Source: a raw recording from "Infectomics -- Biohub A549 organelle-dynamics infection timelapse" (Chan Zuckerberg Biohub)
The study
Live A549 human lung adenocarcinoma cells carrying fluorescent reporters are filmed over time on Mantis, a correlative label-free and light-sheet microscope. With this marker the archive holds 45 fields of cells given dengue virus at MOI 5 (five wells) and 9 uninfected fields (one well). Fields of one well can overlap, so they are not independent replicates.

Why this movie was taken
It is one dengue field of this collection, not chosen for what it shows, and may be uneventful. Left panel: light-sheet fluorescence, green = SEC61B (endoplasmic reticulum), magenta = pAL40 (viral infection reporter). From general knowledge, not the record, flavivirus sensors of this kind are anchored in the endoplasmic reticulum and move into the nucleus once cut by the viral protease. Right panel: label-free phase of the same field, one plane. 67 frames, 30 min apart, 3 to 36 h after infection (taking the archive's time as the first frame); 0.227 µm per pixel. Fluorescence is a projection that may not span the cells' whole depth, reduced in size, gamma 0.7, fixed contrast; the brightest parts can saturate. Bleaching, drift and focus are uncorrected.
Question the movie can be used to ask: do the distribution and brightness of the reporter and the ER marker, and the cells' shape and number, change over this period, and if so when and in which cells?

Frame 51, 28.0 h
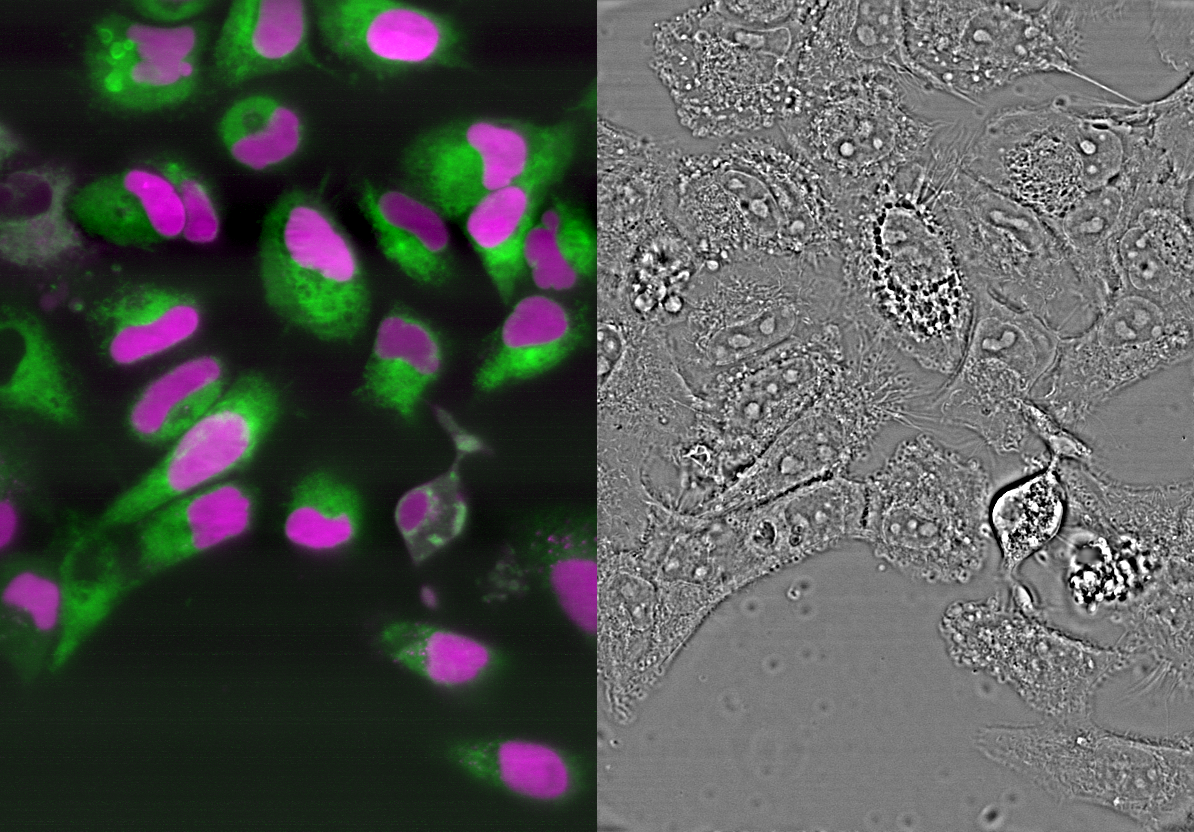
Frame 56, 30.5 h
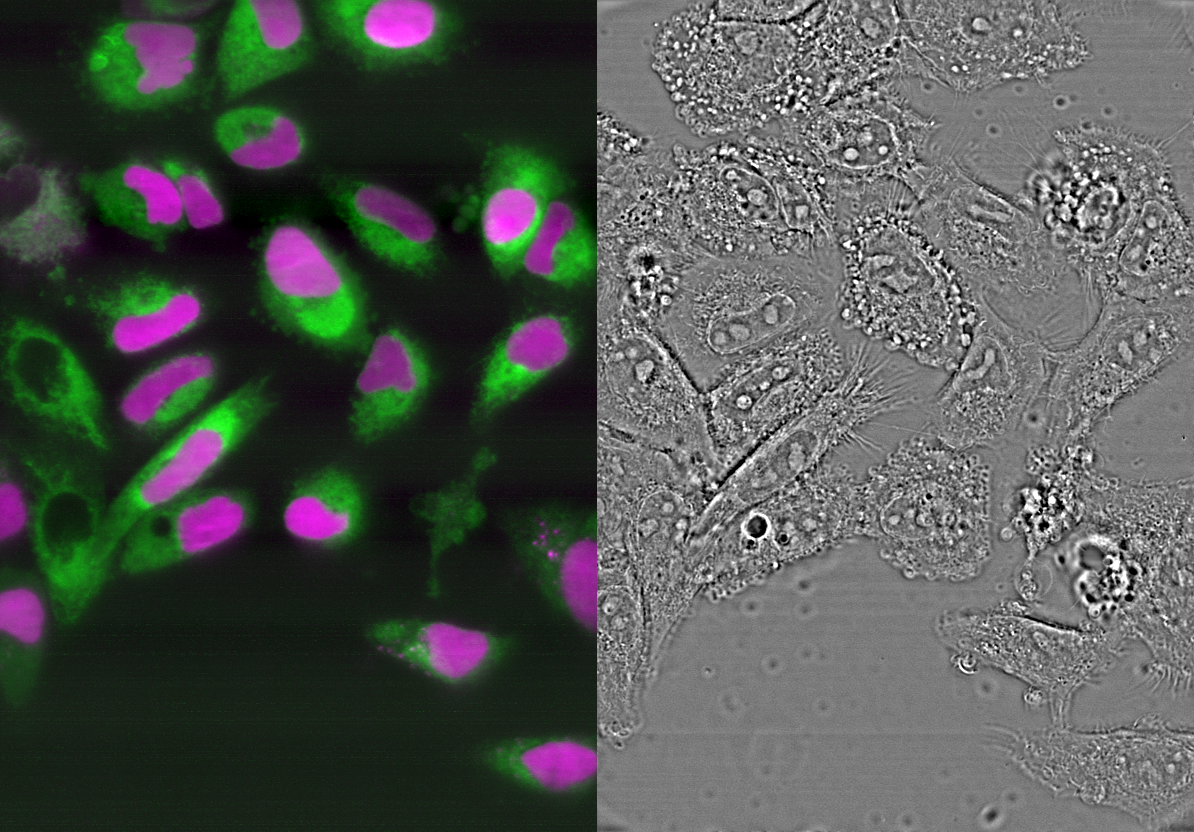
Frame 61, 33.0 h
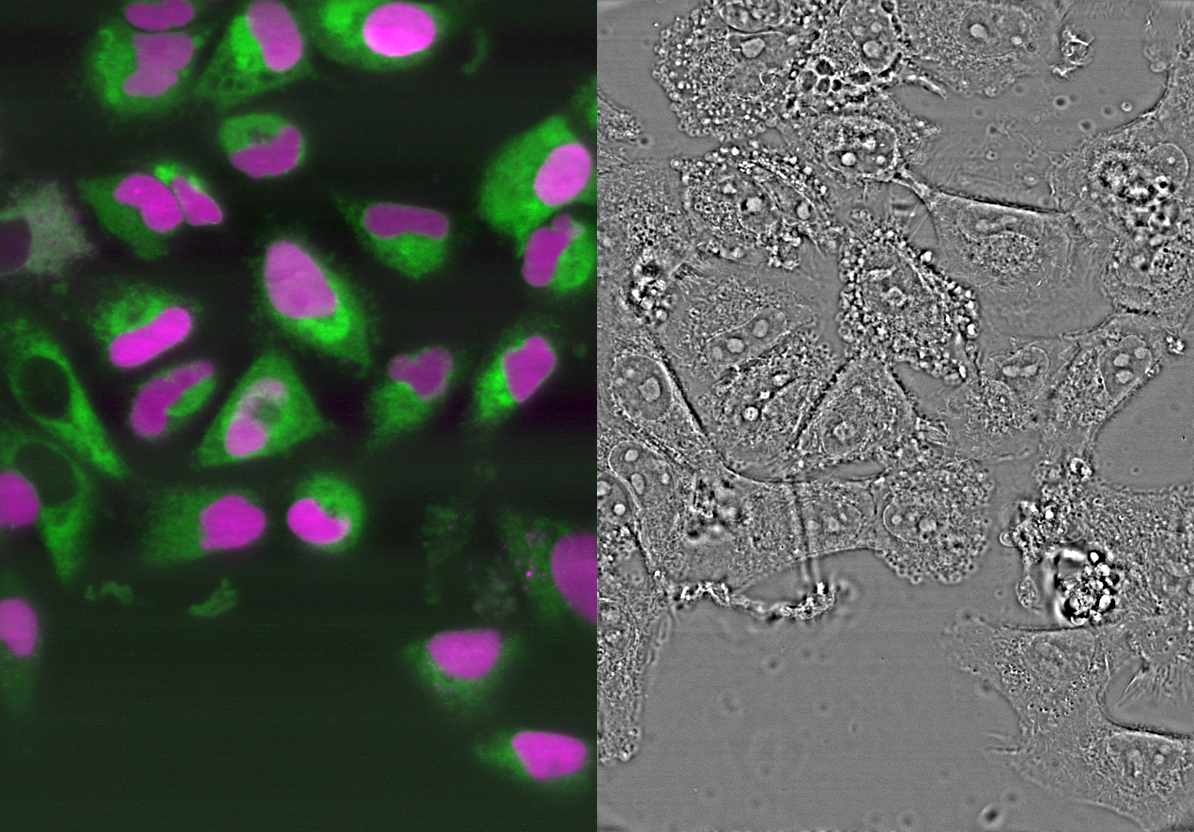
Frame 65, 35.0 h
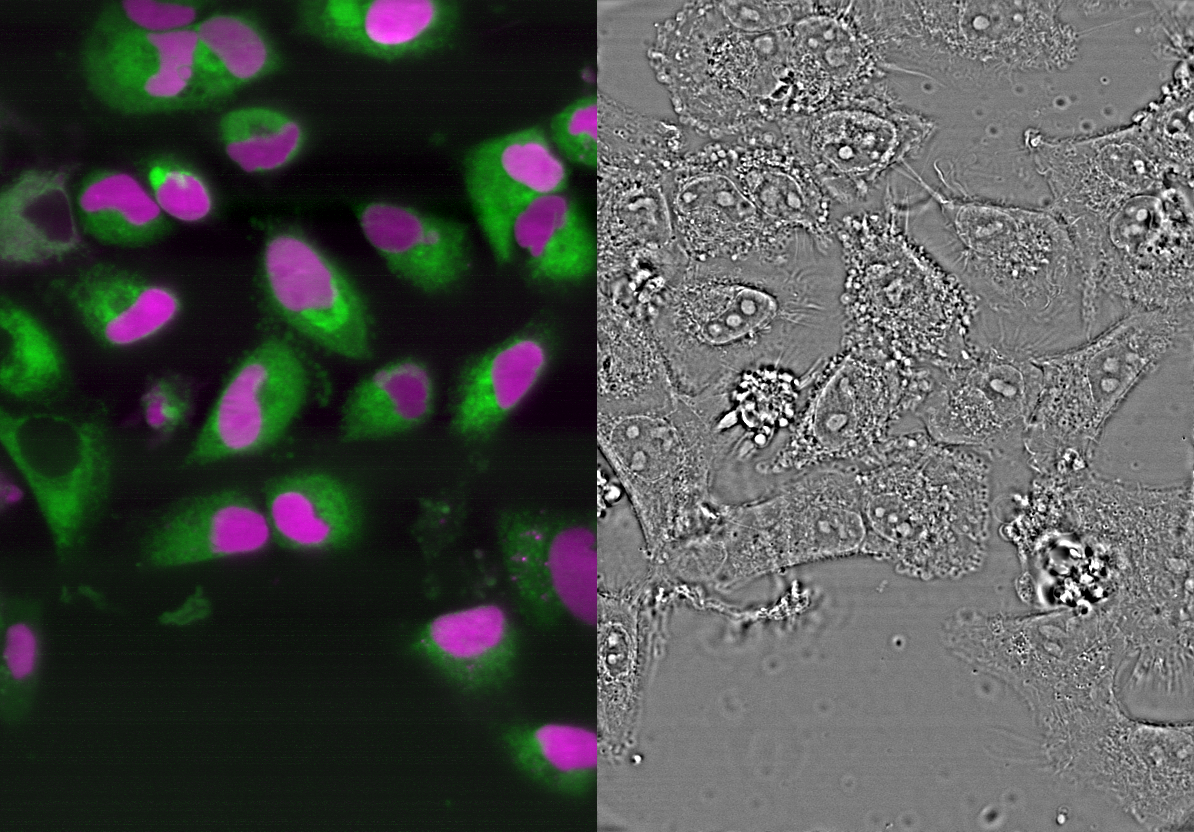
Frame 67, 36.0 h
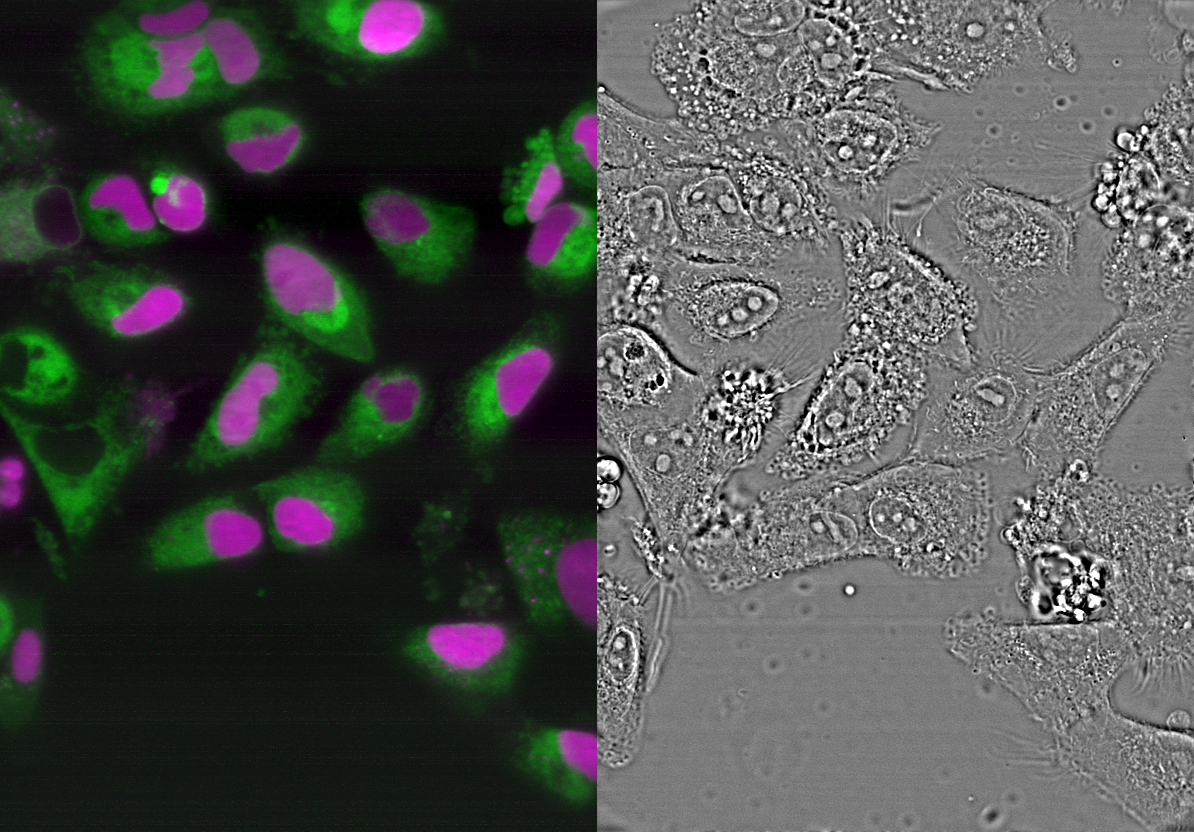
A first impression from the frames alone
The merging cells are probably sisters born about 23 h earlier, so late reopening of a division bridge competes with virus-driven fusion. Seen: the topmost SEC61B-rich cell divides at 11.5-12.0 h, and its two daughters can be followed side by side to the pair whose sharp border disappears between 34.5 and 35.0 h. Their SEC61B becomes continuous and their nuclei touch. Known: dengue envelope protein normally fuses membranes at low pH, so syncytia are not the expected outcome in a lung cell at neutral pH. Inference: an unsealed intercellular bridge may have regressed and widened, perhaps helped by the vacuolation beforehand, making a binucleate cell by failed abscission. True fusion, or one cell sliding over the other, remains possible.

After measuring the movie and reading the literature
Sister cells appear to merge late after division
In one pair of daughter cells in a dengue-exposed culture, the border between them disappears about 23 hours after they were born, but the film cannot show whether an old division bridge reopened, their membranes newly fused, or one cell moved over the other.

What could not be tested comes first. There is no membrane, midbody or DNA label and no depth volume, so cytoplasmic continuity and incomplete abscission are unproven. The proxy available, nuclear reporter equalisation, gave a mixed answer. The whole case is one pair of cells, with three frames after the event.

The first reader's lineage is right. One cell divides between 11.5 and 12.0 h, and its daughters can be followed in every frame to the pair whose border vanishes between 34.5 and 35.0 h. Division leaves a tether: facing nuclear points, a SEC61B thread clearest at 13.0 h, and a midbody-like body to about 19.5 h. A chromatin bridge is plausible but unlabelled. For about 15 h afterwards no tether is recognisable. A border lies between the cells, and the gap in SEC61B is deepest just before it disappears.

From 35.0 h the nuclei touch, the right cell's ER lies between them, and a single row of vacuoles then runs beneath both. The right/left reporter ratio falls from about 1.3 to 0.73-0.81. That suits transfer, but it overshoots equality, begins one frame early, brings no integrated gain on the left, and is matched by the green channel, so nuclear shape could account for much of it. A projection can hide an intact membrane where one cell lies over another, and the single phase plane appears to vary. I give real merger 75% and overlap 25%.

Mechanism is untested. Late regression of an unfinished division (40%) and new fusion (35%) cannot be separated. In an uninfected movie, one sister pair separates, keeps a visible bridge and becomes a lasting binucleate cell about 3 h after division. Sister remerger thus occurs without virus, though much earlier. Late merger was seen in 0 of 4 other movies, which were sampled, not exhaustively tracked. One dengue sister pair is ambiguous, and one apparent non-sister fusion kept its borders. No dengue effect or rate can be claimed.

The nearest paper opened, PMC8699595, describes furrow regression with chromatin bridges; PMC12217976 describes cytokinesis failure and binucleation. What is left as new is the late timing in one dengue-exposed pair, which a limited search did not find reported and which may yet prove to be overlap.

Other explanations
1. New fusion of two already separate cells, viral or stress-related: about 35%. For: about 15 h with no tether seen, then border loss within 30 min; both cells have nuclear reporter; the right one vacuolates from frame 57. Against: no clear non-sister fusion seen in the sampled movies; the one candidate cluster (B_3, frames 51-64) keeps internal borders around a vacuolated dying cell; flavivirus E is described as fusing in acidic endosomes (PMC3206597, opening only). pH and E were not measured.

2. One cell sliding over or wrapping the other with membranes intact: about 25%. For: projection, one phase plane, nuclei in contact, pAL40 not settling at equality, green and red nuclear signals changing together. Against: shared outline and vacuole row at frames 66-67.

3. Tracking error: under 3%.

4. Display or acquisition artefact alone: unlikely. Fluorescence frame-to-frame correlation is 0.81-0.90 with no repeated frame, and neighbouring borders persist across frames 64-65. The phase plane does seem to vary (its frame correlation is only 0.05-0.13), so loss of the border in phase alone would not be enough.

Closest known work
Nearest opened: PMC8699595 (passages), a review of the abscission checkpoint. Same: cytokinesis with chromatin bridges can end in cleavage furrow regression and tetraploid cells. Left as new: only the timing (about 23 h) and the dengue-exposed setting, in one pair; the passages read report neither.

PMC12217976 (opened at passages): human cells lacking BLM abandon cytokinesis under replication stress and become binucleate. Same outcome; no infection; no such late merger in the passages read.

PMC13743039 (not opened, abstract): unresolved DNA bridges in C. elegans lem-3 mutants give stable bridges and binucleate sister syncytia. Another organism.

PMC3118360 (not opened, abstract): yellow fever E causes syncytia in insect cells, called characteristic of flaviviruses. Bears on the fusion rival.

PMC3206597 (not opened, opening): flavivirus fusion in acidic endosomes.

PMC5697845 (not opened): dengue protease reporter precedent only.

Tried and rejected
Nuclear pAL40 equalisation as proof of shared cytoplasm: crosses equality, shifts one frame early, no integrated gain on the left, and green moves with red; the right nucleus also touches the image edge at frames 60-63.

Cytoplasm boxes: SEC61B left/right 0.194/0.234 at frame 63, 0.179/0.176 at 66, 0.211/0.180 at 67. Compatible with mixing, but hand-placed small boxes, moved between frames, with scatter; red values uninformative and the frame 61 left box is raised. Not used.

Ridge detection of the tether: convincing only at frame 21. pAL40 on the thread: not above background.

A_4 sister pair (division about frame 25): SEC61B looks shared at frames 57-61, but a line remains between the nuclei and pAL40 stays unequal; ambiguous, not counted.

B_3 cluster as non-sister fusion: internal borders persist; not counted.

Uninfected pair in A_2_000000: thin lines remain in phase at frames 10-13 although SEC61B is continuous by frame 11; it was followed at about every fourth frame to 60, then 66. A_2_001002 was seen at ten time points only.

